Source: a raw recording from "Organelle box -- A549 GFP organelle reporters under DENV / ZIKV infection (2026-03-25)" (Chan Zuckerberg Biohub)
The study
Live A549 human lung adenocarcinoma cells, each well carrying one GFP-tagged marker (NPM1, H2BC21, ACTB, SLC3A2 or G3BP1), were imaged in 3D every 6 h on a spinning-disk confocal: two uninfected wells, one with Dengue virus and one with Zika virus. The collection allows a marker to be compared across these conditions over time.

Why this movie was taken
It is one field of uninfected control well B5, one of 17 control fields with this marker (wells A5 and B5). Left, grey: GFP-tagged G3BP1, a marker for stress granules, as a maximum projection that may not span the cells' whole depth, shown with gamma 0.7; the brightest parts can saturate. Right, grey: label-free phase of the same field, one plane, reconstructed from brightfield. Scale 0.353 µm per pixel. Only 4 frames, at 0, 6, 12 and 18 h after the first, so cells can move, divide or detach unseen between frames. Filming began a few hours after virus was added to the infected wells; none is reported for this well. No correction for bleaching, drift or focus was added. The field was not chosen for what it shows and may be uneventful.

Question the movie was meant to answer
Without virus, how is G3BP1 distributed in the cells, and do its distribution, cell shape or cell number change over 18 h?

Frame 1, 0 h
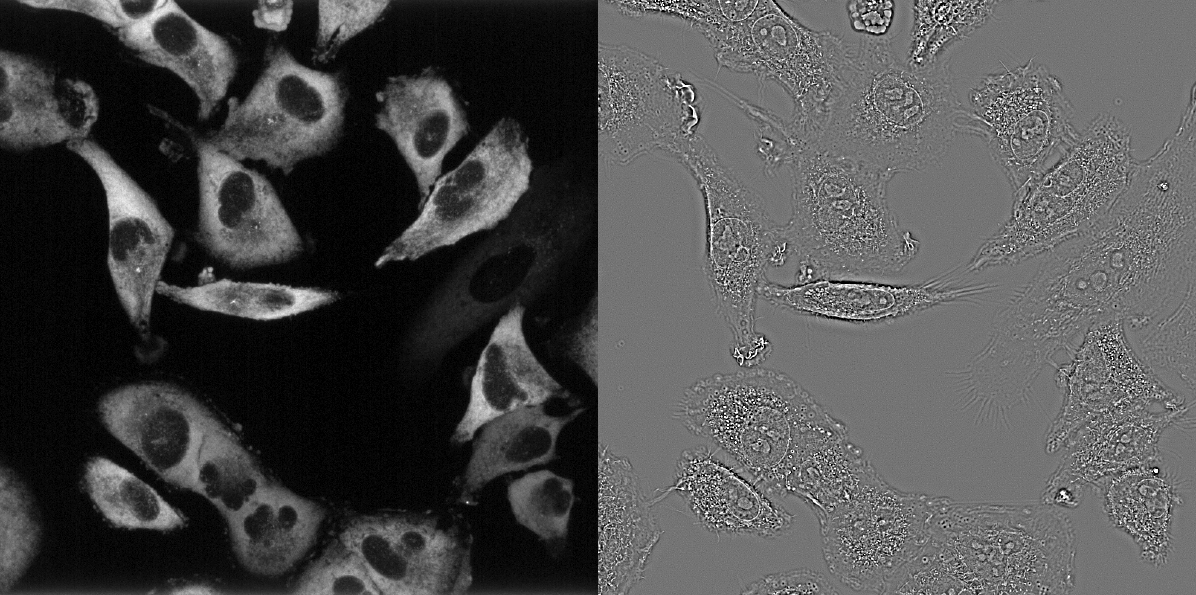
These uninfected A549 cells hold G3BP1 in its dispersed, unstressed form: GFP-tagged G3BP1 fills the cytoplasm fairly evenly and is kept out of the nuclei, which stand out as dark ovals or lobes.

G3BP1 is an RNA-binding protein. From other work, when translation initiation stalls and ribosomes run off, the exposed mRNA lets G3BP1 crosslink ribonucleoproteins into stress granules, usually many scattered cytoplasmic foci; while ribosomes stay loaded, it remains soluble. Flaviviruses can interfere with this response, so this well supplies the baseline for the Dengue and Zika wells.

No cell shows that granule pattern now. Several carry only one small bright spot or tight cluster beside the nucleus, often in a dimmer zone where organelles probably exclude cytosol. The position suggests a centrosomal or Golgi-area accumulation rather than a stress response, but the marker alone cannot settle this. G3BP1 level differs between cells, and one large, flat cell is very dim, probably from lower expression and thinness.

The subconfluent cells are attached and range from spindle-shaped to broadly spread. Phase shows nucleoli, granular cytoplasm and fine fibres at some edges, probably retraction fibres. Several nuclei are deeply lobed, as is common in aneuploid cancer lines. A few small, blebbed bodies may be dead-cell remnants.

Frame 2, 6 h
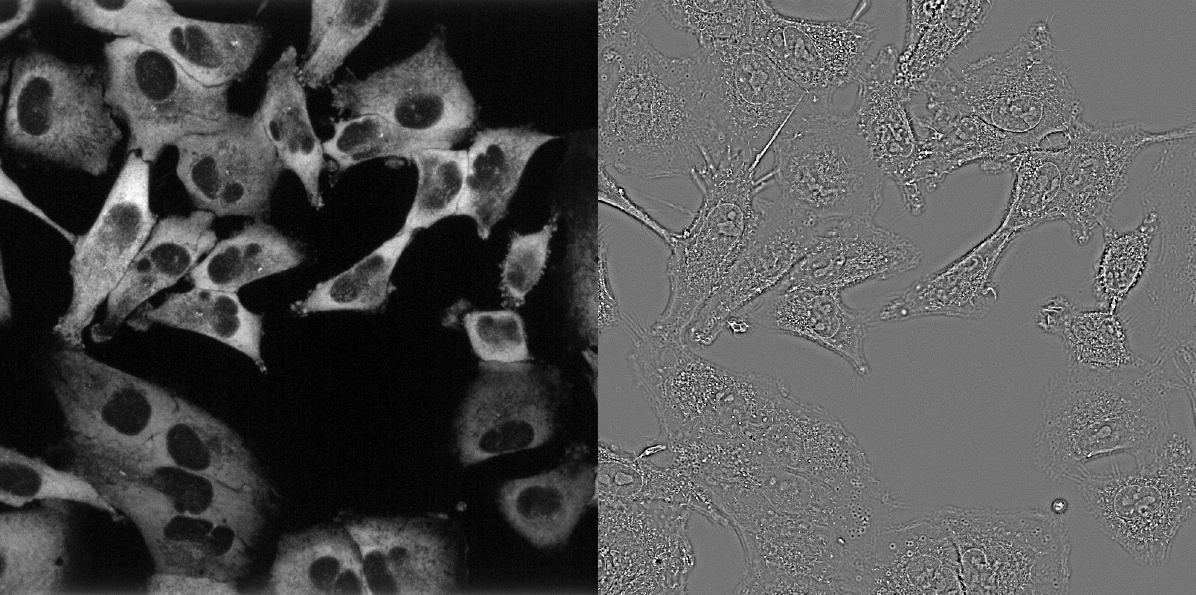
The uninfected cells keep G3BP1 soluble while they move and divide. The protein still fills the cytoplasm and spares the nuclei, and no cell has scattered granules, so nothing here suggests a stress response. Many cells, including newcomers to the field, have one spot or small cluster beside the nucleus. That recurrence weakens a transient stress explanation and favours a pericentrosomal or Golgi-area structure.

The field holds about half as many nuclei again (roughly 19 to 29), and the gap in its upper middle is partly filled. A549 cells take about 21 h between divisions (PMC4964947), so division alone would add only about a fifth in 6 h; cells crawling in from outside probably supplied much of the rest. Division is nonetheless likely at the right, where two compact cells are linked in phase by a thin bridge about 5 µm long. One has a blebbed edge and a weakly excluded nucleus. They are probably daughters late in cytokinesis, although a retraction fibre could look similar. Few other cells can be traced with confidence across 6 h.

Cells in the lower-left group have flattened into a broad sheet, with fine seams marking parts of the borders between its nuclei. The bright elongated cell's less dark nucleus probably reflects cytoplasm above or below it in the projection, rather than nuclear G3BP1.

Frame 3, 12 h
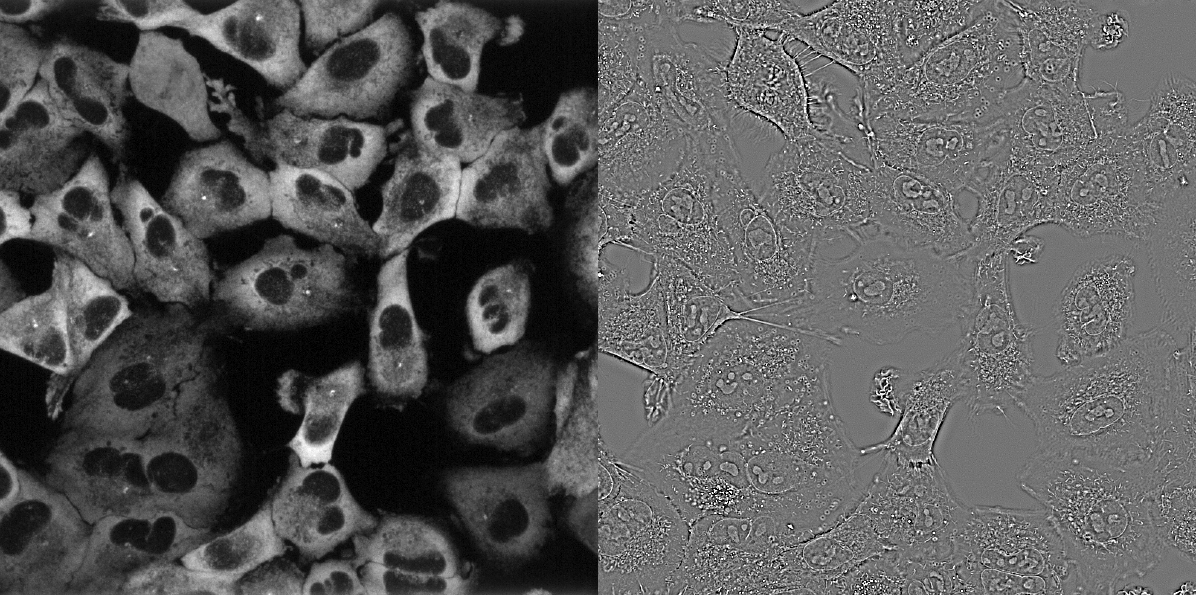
The uninfected cells keep proliferating with G3BP1 still soluble, and one is very probably caught in mitosis. In the upper left, a smooth, teardrop-shaped cell has no excluded nucleus: G3BP1 fills it almost uniformly around a faint, bar-shaped central shadow, and phase shows coarse texture along that bar and retraction fibres at the edges. Nuclear-envelope breakdown would let cytoplasmic G3BP1 spread this way, with chromosomes gathering into a plate seen edge-on as the shadow. The cell is not fully rounded, but mitotic cells in another uninfected field of this marker show the same bar, and one of those is not round either. Near the bottom edge, two parallel, bar-shaped nuclei already have envelopes and nucleoli, so they are in interphase; a fine seam running between them favours two abutting cells over one binucleate cell.

The field holds over a quarter more nuclei (roughly 29 to 37), close to what division alone could add in 6 h, though migration may still contribute. Many cells are now more polygonal and in contact. Few individuals can be followed.

No cell has scattered granules. Many still carry one compact spot or close pair beside the nucleus, which strengthens the pericentrosomal reading without proving it. The dim lower-left sheet remains spread, with several nuclei and only partial seams between them.

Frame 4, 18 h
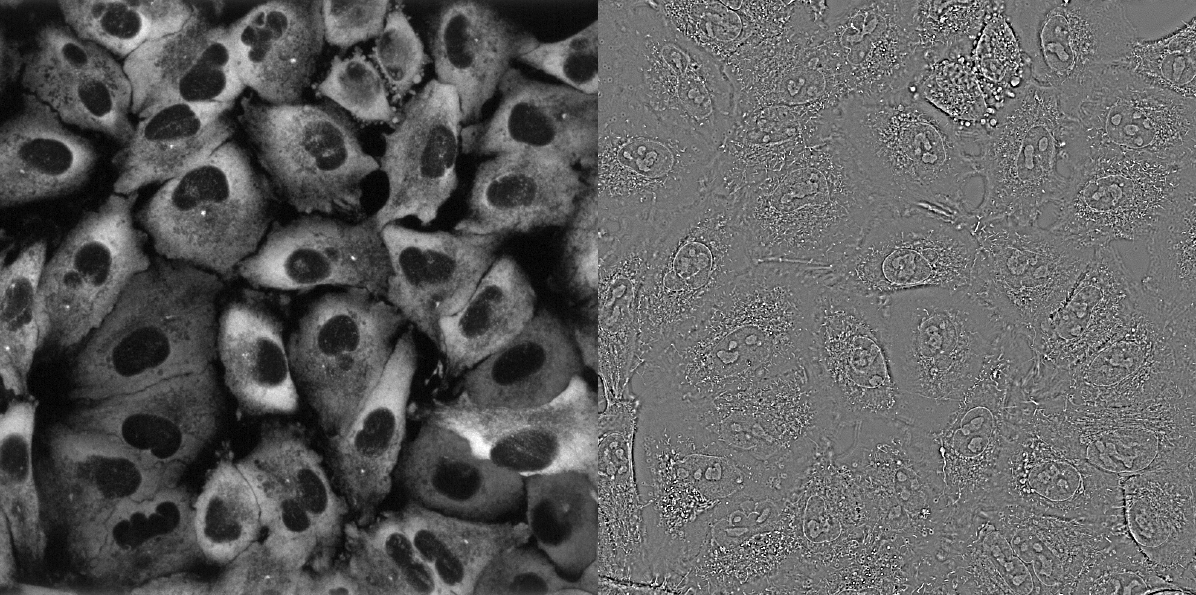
The uninfected cells have knitted into a nearly confluent layer, still without switching on a stress response. The central gap is now occupied, yet the nuclear count has barely risen since 12 h (roughly 37 to 40), so migration and spreading probably closed it more than division did. The seams in the dim lower-left sheet, only partial before, now run more continuously between some of its nuclei, which supports separate, thinly spread cells.

Near the top, two adjoining compact cells have blebbed edges, dense texture in phase and weakly excluded nuclei. They are probably daughters re-spreading after mitosis, since blebbing is common then, but early cell death could look similar. The teardrop-shaped cell cannot be traced, so how its division ended is unknown, and nothing shows that this pair came from it.

G3BP1 stays diffuse and largely cytoplasmic, with wide differences between cells, and no cell has scattered granules. A very bright cell at the right meets or overlaps much dimmer neighbours along a sharp edge, so level varies from cell to cell even where they touch. Single spots or small clusters beside many nuclei persist as an unstressed feature, still consistent with a pericentrosomal site. Across 18 h, then, crowding and cell shape changed while G3BP1's overall distribution did not.

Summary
Uninfected A549 cells kept G3BP1 soluble while a sparse population became a nearly confluent layer. From other work, G3BP1 condenses with mRNA released from ribosomes when translation initiation stalls (PMC10824102); here it stayed diffuse and mostly outside the nuclei, with no scattered granules at any time sampled. At 0 h, the cells were spindle-shaped or spread, with wide gaps. Nuclei in the field rose from roughly 19 to 29 by 6 h and 37 by 12 h. The first rise is faster than A549's cycle of about 21 h (PMC4964947) would give by division alone, so immigration probably contributed much of it. Division probably contributed too: at 6 h two compact cells were joined by a thin bridge, and at 12 h a teardrop-shaped cell with G3BP1 across its nuclear region and a bar-shaped shadow was very probably in mitosis. By 18 h, the central gap had filled with only about 40 nuclei, so migration and spreading probably did most of the closing. Two adjoining blebbed cells were then probably re-spreading daughters, although early death is possible. Many cells had a compact G3BP1 spot or cluster beside the nucleus, a feature seen throughout.

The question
Mostly answered for this field. All four frames show that, without virus, G3BP1 is diffuse in the cytoplasm and largely kept out of nuclei; the 12 h teardrop-shaped cell is the main exception. That overall distribution did not change. Cells with many bright granules are obvious by 18 h in one Dengue and one Zika field shown with the same contrast, so the pattern would have been seen here. Cell number roughly doubled, mostly by 12 h, and cells became more polygonal and connected by 12 and 18 h. The frames cannot give the exact shares of division and immigration, because few cells can be traced across 6 h. Granules that formed and dissolved between frames would be missed, as could very small ones. This is one of 17 control fields, and it cannot show what either virus does.

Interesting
1. Many unstressed cells carry one G3BP1 spot or close cluster beside the nucleus, here and in the two other control fields examined. It could mark the centrosome or Golgi area, or be a tag aggregate or autofluorescent lysosome. Its recurrence is clear, its identity unknown. Co-staining for pericentrin, a Golgi marker and endogenous G3BP1, with untagged cells as controls, would tell.

2. Many nuclei are deeply lobed or appear in pairs, and the dim lower-left sheet holds several nuclei. Seams run between some of them from 6 h on and are clearest at 18 h, which weakens a syncytium reading. Chromosome missegregation or failed cytokinesis is possible, but I am unsure. Membrane and DNA labels filmed every few minutes would show how these nuclei arise.

3. G3BP1 signal differs widely between neighbours, with the flat cells dimmest. Thickness probably contributes, but expression may vary too. In cell lysates, added G3BP1 drives condensation in a concentration-dependent way (reviewed in PMC10824102), so level could matter for stress responses. Volume-normalised intensity followed by arsenite treatment would test it.

4. G3BP1 foci in the infected wells need not be stress granules. In A549 cells, double-stranded RNA gives small RNase L-dependent bodies that also contain G3BP1 (PMC10830107). Comparing RNase L-knockout cells would separate the two.

